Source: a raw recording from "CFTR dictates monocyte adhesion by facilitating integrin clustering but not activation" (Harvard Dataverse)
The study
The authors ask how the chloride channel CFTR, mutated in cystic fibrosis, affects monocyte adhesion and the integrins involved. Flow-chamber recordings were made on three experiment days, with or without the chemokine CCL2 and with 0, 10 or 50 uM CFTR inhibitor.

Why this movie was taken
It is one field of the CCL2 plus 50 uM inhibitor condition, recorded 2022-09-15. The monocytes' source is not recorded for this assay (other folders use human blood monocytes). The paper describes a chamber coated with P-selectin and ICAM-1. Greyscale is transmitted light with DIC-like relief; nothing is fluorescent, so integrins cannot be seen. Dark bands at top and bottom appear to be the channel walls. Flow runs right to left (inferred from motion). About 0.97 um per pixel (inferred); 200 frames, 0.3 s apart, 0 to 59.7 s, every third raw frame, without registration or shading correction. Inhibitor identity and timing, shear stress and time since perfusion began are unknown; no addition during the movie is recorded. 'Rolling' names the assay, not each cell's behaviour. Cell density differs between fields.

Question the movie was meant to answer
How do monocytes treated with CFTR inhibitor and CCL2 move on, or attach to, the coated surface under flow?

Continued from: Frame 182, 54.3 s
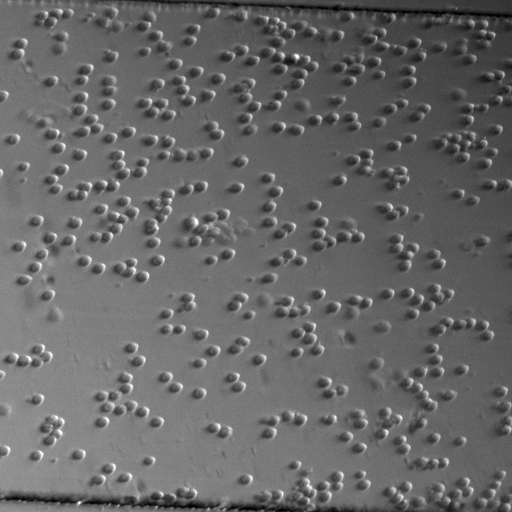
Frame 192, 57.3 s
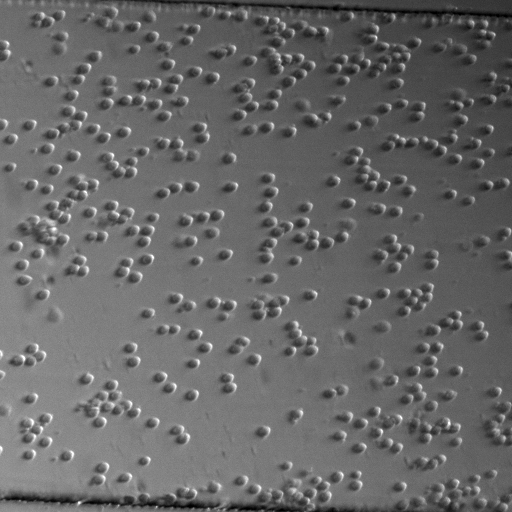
Drag repeatedly strips and redeposits the same loosely held monocytes. The smeared mid-channel heap sweeps an overlapping column downstream, travels about 130 µm by 55.8 s, packs onto slow cells and creeps until 56.7 s, then surges another 30 µm or so. Slow rollers are left along its path, probably because their own selectin bonds outlast their contacts with the heap.

Toward the lower wall, about three cells leave a row between 54.9 and 55.2 s and a similar number appear roughly 150 µm downstream on a loose group, which becomes a heap. If they are the same cells, they were free for only an instant; one former neighbour stays behind, rolling slowly.

The flat upstream raft had not truly settled: by 55.5 s its leading part has bunched and pulled clear, then draws into a chain, its front advancing some 50 µm.

Most singles roll at about 1–4 µm/s. Several isolated cells and a lower pair remain fixed and round, so arrest persists without visible spreading.

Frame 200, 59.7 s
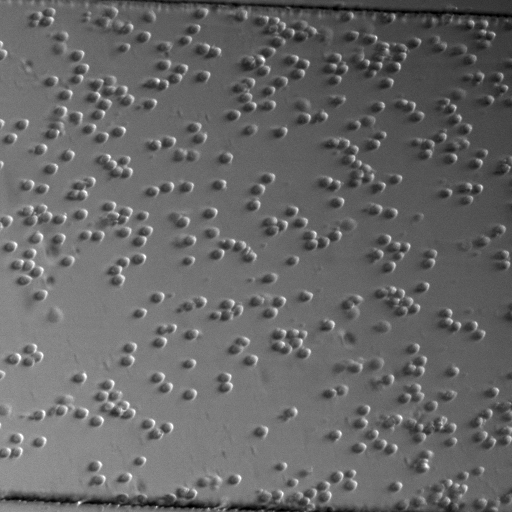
The monocytes end the minute as they began, with drag stripping loosely held groups while the coating keeps most single cells rolling. The mid-channel heap slows at 57.6 s, then has left the field by 58.2 s; slow cells remain along its path, probably held by their own P-selectin bonds. Toward the lower wall, a compact group draws out downstream into a string of spaced cells. In mid-channel, about three cells leave the bottom of a slow column between 58.8 and 59.4 s and stop against a single roller after some 25–30 µm. The upstream chain pulls apart: its front advances about 55 µm over slow rollers, leaving a few cells behind.

Singles still roll at about 1–4 µm/s, and about a fifth of the cells that can be followed are not measurably moving, much as at the start, so this field shows no obvious shift toward wholesale arrest. Isolated cells and a lower pair stay fixed and round, consistent with integrin-mediated arrest, although the bond is unseen. Whether CFTR inhibition reduced arrest can only be judged against the matching CCL2 fields without inhibitor.

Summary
In this model of an inflamed vessel wall, monocytes are held against flow by bonds to the coating. In other work, brief P-selectin–PSGL-1 bonds support rolling, and CCL2 can activate integrins that bind ICAM-1 and stop the cell; in neutrophils, P-selectin binding alone can also activate β2 integrins (PMC9692129). Here most single cells rolled throughout (0–59.7 s), usually at about 1–4.5 µm/s (median about 2), and stayed round. In each interval about a fifth did not measurably move; dozens held one place for 20 s or more.

Clumps behaved differently. They moved in bursts of about 20–50 µm/s, with jumps above 150 µm/s, ran onto slower cells, stalled and broke apart. A mid-channel mass packed by 6.6 s and split just after 10 s. A later heap flattened by 37.8 s, then tore in two. Large clumps left the surface or field at 9.0, 50.4 and 53.4 s. Groups spread into rings or chains and restacked, so neither settling nor release won. Some released cells were caught again within about 0.3 s (28.2 s). Probably drag strips cells with few bonds of their own, while better-bonded neighbours remain. Hundreds of cells were still at the surface at the end.

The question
The movie answers this partly. It shows how these monocytes move: mostly slow rolling, with intermittent collective sliding, release, recapture and a stationary minority. A mid-channel cell and a lower pair stayed in place from 0 to 59.7 s while neighbours were replaced. A few cells also switched: two shed by a clump near the lower wall stopped by about 10 s, and two that rolled in stopped near 17 and 24 s; all four then held almost still to the end. One cell fixed for 19 s began rolling when fast cells ran into it. So arrest starts, lasts and can be undone here. Integrin binding is unseen, and nonspecific sticking is possible. Whether the inhibitor caused this pattern cannot be judged without matched CCL2 fields, replicate counts and tracked velocities. One field without CCL2 or inhibitor from the same day gave a similar rolling speed and about 15% stationary, so these figures alone show no drug effect.

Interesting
1. Clumps outran single rollers and moved in stop-and-go bursts (6.6, 12.9, 36.3 s). Cell-cell contacts may make adhesion collective, with stacked cells feeling more drag per coating bond. The behaviour is clear; the cause is uncertain. Vary cell density, block PSGL-1 or L-selectin, and image from the side.

2. Stationary cells stayed round for up to a minute, even where nearby cells rolled past. This could be arrest without spreading, or a damaged or nonspecifically stuck subset. I am confident they were immobile but not why. Test with viability dye, β2-integrin or ICAM-1 blockade, EDTA and longer recordings; a minute may be too short for spreading.

3. Several defocused, round cells kept their positions throughout. They may be attached to another channel surface, suggesting some adhesion independent of the coating. I am moderately sure of a different plane, less of its identity. A focal stack and an uncoated channel would test this, and they should be excluded from arrest counts.

